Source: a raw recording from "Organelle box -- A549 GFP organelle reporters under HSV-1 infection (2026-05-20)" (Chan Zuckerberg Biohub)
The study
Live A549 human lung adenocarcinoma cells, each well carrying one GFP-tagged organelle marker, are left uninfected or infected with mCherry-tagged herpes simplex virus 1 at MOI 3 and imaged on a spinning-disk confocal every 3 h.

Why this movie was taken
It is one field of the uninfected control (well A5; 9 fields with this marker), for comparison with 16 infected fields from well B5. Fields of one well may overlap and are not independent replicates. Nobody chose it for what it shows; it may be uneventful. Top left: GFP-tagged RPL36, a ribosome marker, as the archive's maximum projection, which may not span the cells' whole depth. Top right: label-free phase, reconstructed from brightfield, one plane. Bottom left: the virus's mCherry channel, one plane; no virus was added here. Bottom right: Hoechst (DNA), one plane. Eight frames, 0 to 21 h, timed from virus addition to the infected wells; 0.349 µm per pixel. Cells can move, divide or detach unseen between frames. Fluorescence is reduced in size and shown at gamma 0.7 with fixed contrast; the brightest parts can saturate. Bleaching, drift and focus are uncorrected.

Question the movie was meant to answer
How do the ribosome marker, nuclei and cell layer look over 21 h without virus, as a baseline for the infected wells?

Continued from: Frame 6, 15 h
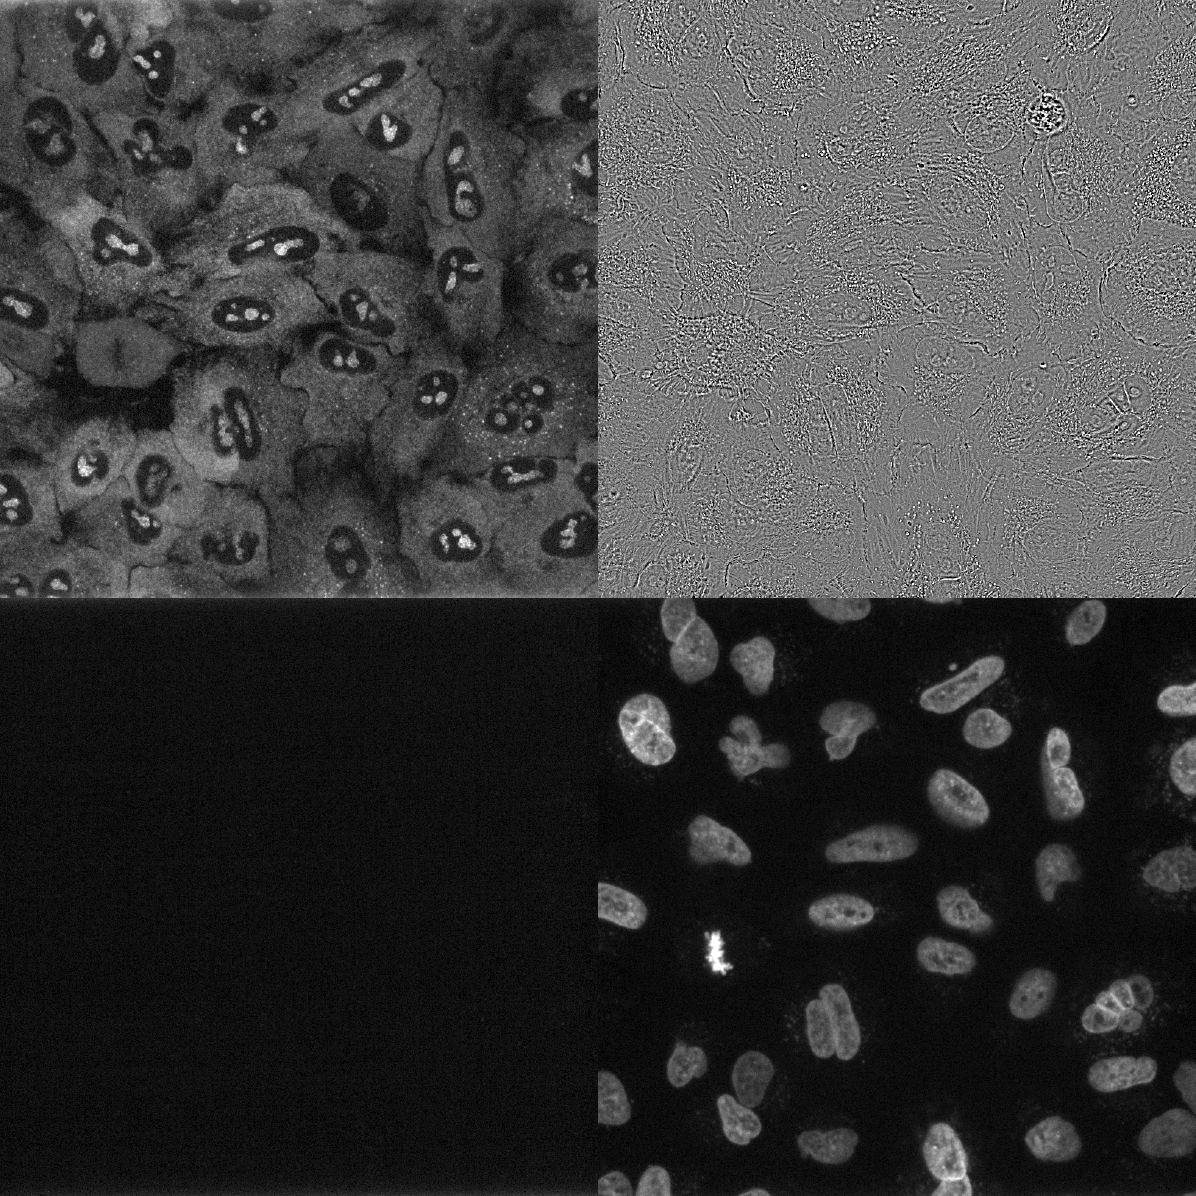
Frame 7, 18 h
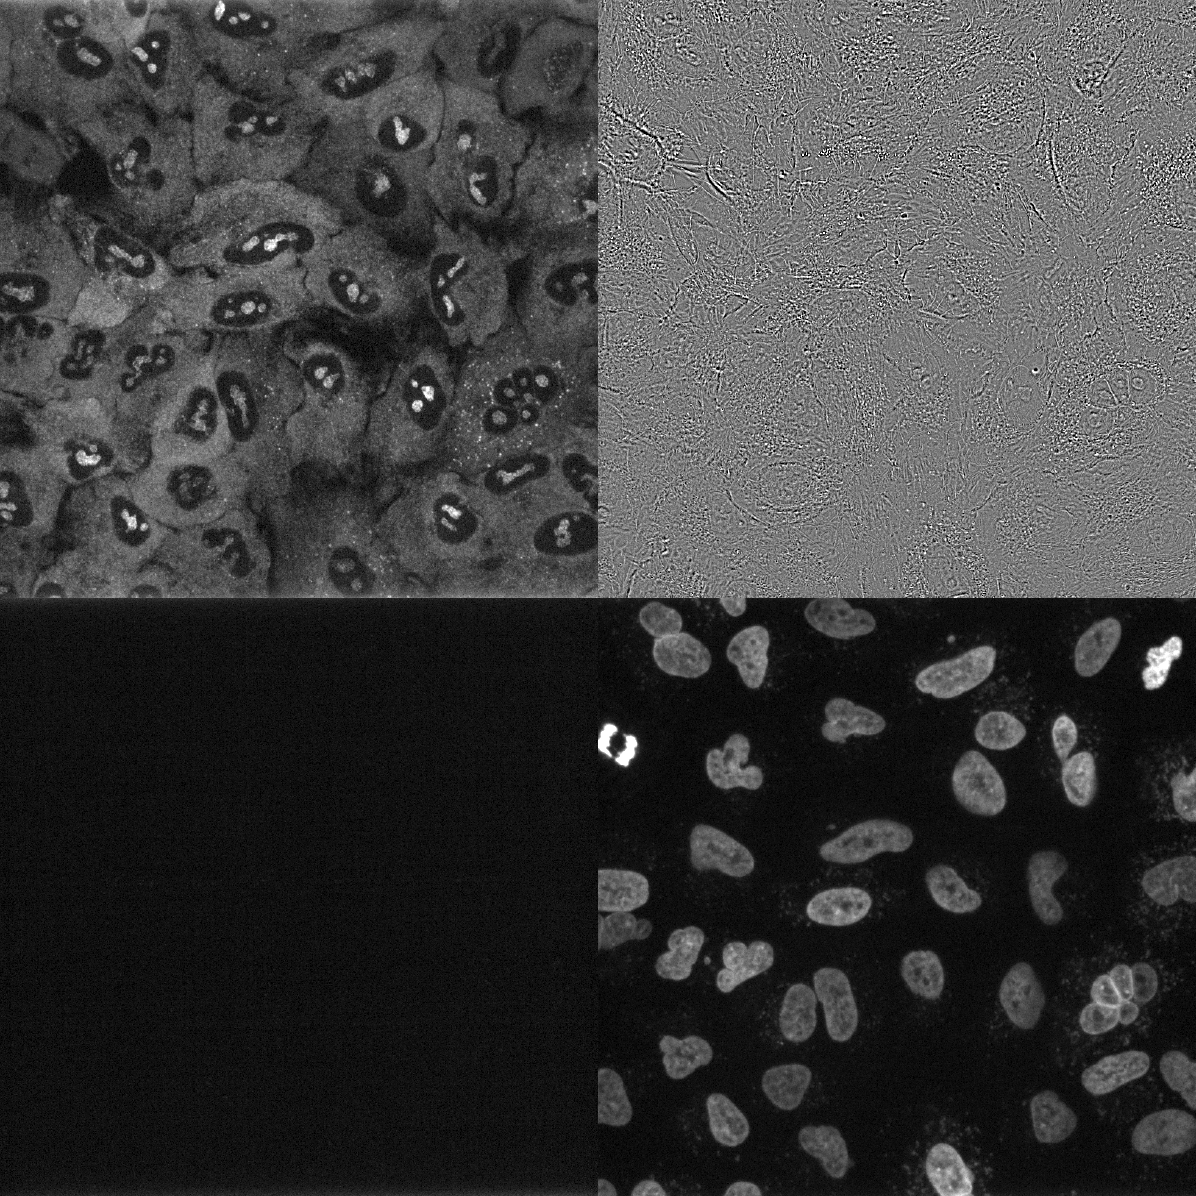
The cell caught at the metaphase plate has finished dividing: two lobed, decondensed nuclei, each with RPL36 nucleoli, now lie where the plate was. The daughters have re-spread over the space left by rounding, so mitotic exit and nucleolar rebuilding took no more than 3 h, as in the earlier divisions. A DNA speck between them could be a lagging chromosome left as a micronucleus.

Two more cells are now mitotic. At the far left, the large creased nucleus has probably become the bright ring-like chromosome mass, either prometaphase/metaphase seen end-on or early anaphase. Its cell has lost its nucleoli and pulled back, opening an RPL36-poor gap that phase shows crossed by thin strands, probably retraction fibres. At the upper right, condensed, irregular chromosomes lie in a cell with only faint RPL36 speckles, suggesting prometaphase. The creases I called envelope folds may partly have been a nucleus preparing to divide.

Most interphase neighbours keep bright nucleoli, and the undivided nucleus that was faint at 12 and 15 h has regained its own, so that dimming was reversible and needed no division. A nucleus at the lower left, probably one of the two lobed sisters followed since 0 h, now has only patchy, dim nucleolar RPL36, the end of a decline since about 9 h. The multilobed cluster persists without dividing. The mCherry channel stays dark.

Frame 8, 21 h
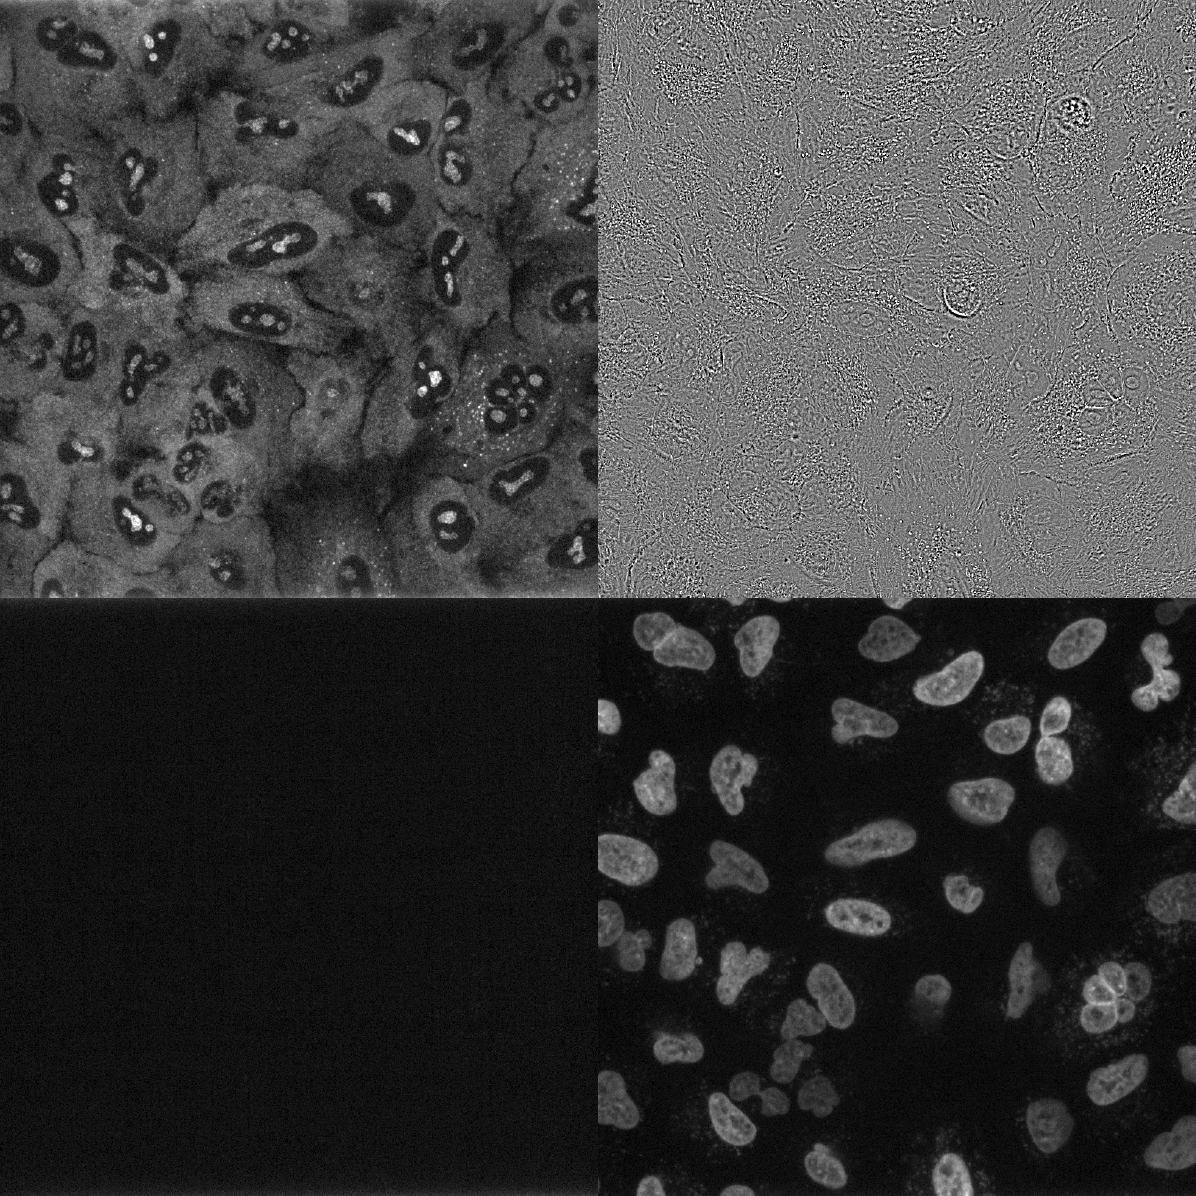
The layer is still proliferating, and the mitoses seen at 18 h have ended. At the far left, the ring of chromosomes has given way to a nucleus with bright nucleoli and probably a second one cut by the field edge, and the cells have re-spread over the gap. The upper-right mitosis has left a chain of three joined lobes with nucleoli; these could be touching daughters or one misshapen nucleus after incomplete segregation.

Lower left of centre, two nuclei have been replaced by four smaller, mostly lobed ones with patchy RPL36 foci, so two cells probably divided unseen and are rebuilding nucleoli. They are probably the lobed sisters present at 0 h, which would put at least 18 h between their birth and division.

The two sisters born at 9 h behave differently: in both, the Hoechst outline has shrunk by about a third, nucleolar RPL36 has faded to small foci and nuclear exclusion is nearly lost. One is creased beneath a refractile, rounded contour; the other has a blurred, out-of-focus edge, so a nucleus tilting or rising under thicker cytoplasm could explain part of this. Mitotic entry would look similar, as in the nuclei that faded before dividing between 9 and 12 h, but only 12 h after birth it would be early; shared stress is possible.

The multilobed cluster persists and mCherry stays dark, so lobed nuclei and nucleolar loss alone cannot diagnose infection.

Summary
These A549 cells close free space by spreading and migrating, then proliferate, while RPL36 cycles through nucleoli with the cell cycle. At 0 h RPL36-GFP filled the cytoplasm and nucleoli but was low in the nucleoplasm, matching the known route of import, nucleolar assembly and export. A cell-free gap of about 5,400 µm² stood open at 0 h. Bordering cells extended thin cytoplasm over it (3,000 µm² at 3 h), bridged it by 6 h (1,100 µm²) and moved in behind their edges, covering it by 9 h without a mitosis being seen at its rim. One cell that moved in probably divided between 12 and 15 h.

Mitotic figures were caught at 9 h (one), 15 h (one) and 18 h (two), and other divisions were inferred from new nuclear pairs. Mitotic cells lost bright nucleolar RPL36 and kept it in the cytoplasm; small RPL36-poor spaces opened beside some as they retracted. Two nuclei had already faded at 9 h, before pairs replaced them at 12 h. Most daughters had nucleoli in the next frame, although some presumed young daughters needed another. At 21 h most nuclei still had nucleoli, but the two sisters born at 9 h had largely lost theirs.

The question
The movie answers this clearly in pattern, but only partly in numbers. Without virus, most interphase nuclei keep distinct nucleolar RPL36 and dark nucleoplasm throughout, the nucleoplasmic signal staying near 0.3 of the cytoplasmic signal in the typical nucleus; the layer closes its gap by 9 h and rises from roughly 30 to nearly 50 nuclei, with some cells possibly entering or leaving the field. The mCherry channel stays essentially dark. The baseline includes lobed nuclei, nuclear clusters, DNA specks, creased chromatin and nucleolar loss before (9 h), during (15 h) or just after (12 h) mitosis, in one undivided nucleus that recovered (12 to 18 h), and in the sisters at 21 h. None of these in a single cell can indicate infection. How many cells do it may: weak nuclear exclusion appeared in at most 2 scored nuclei per frame here and 5 of 27 in another uninfected field, but in 16 of 23 at 12 h in one infected field. Uncorrected bleaching, focus and changing cell thickness prevent conclusions about ribosome amount, and this is one field of one well.

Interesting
1. Nucleolar RPL36 faded in two nuclei before they apparently divided (9 to 12 h), in one that never divided and recovered by 18 h, and in both 9 h sisters at 21 h. Fading therefore has more than one cause; candidates are mitotic entry, less ribosome assembly, and a nucleus moving out of the projected depth. The sister lineage is well supported, the cause is not, and re-entering mitosis 12 h after birth would be early. Imaging z-stacks every 10 min with a cell-cycle reporter, p53/p21 and caspase reporters would test it.

2. The multilobed cell is present from 0 h and stays undivided to 21 h, with nucleoli in its lobes and scattered RPL36 and Hoechst specks in its cytoplasm. It may be arrested after failed mitosis, with lysosomal accumulation. Persistence is clear; arrest and speck identity are guesses. Lamin, EdU, senescence and LysoTracker staining, with untagged controls, could separate these.

3. Several presumed daughters are lobed or have DNA specks (12, 18, 21 h). This could be A549 chromosomal instability, normal early-G1 shape, or damage from Hoechst and light; strong illumination is known to prolong mitosis in human cells [PMC10620154]. The shapes are clear, the cause uncertain. Compare mitotic errors with and without Hoechst and illumination, scoring centromeres and micronuclei.

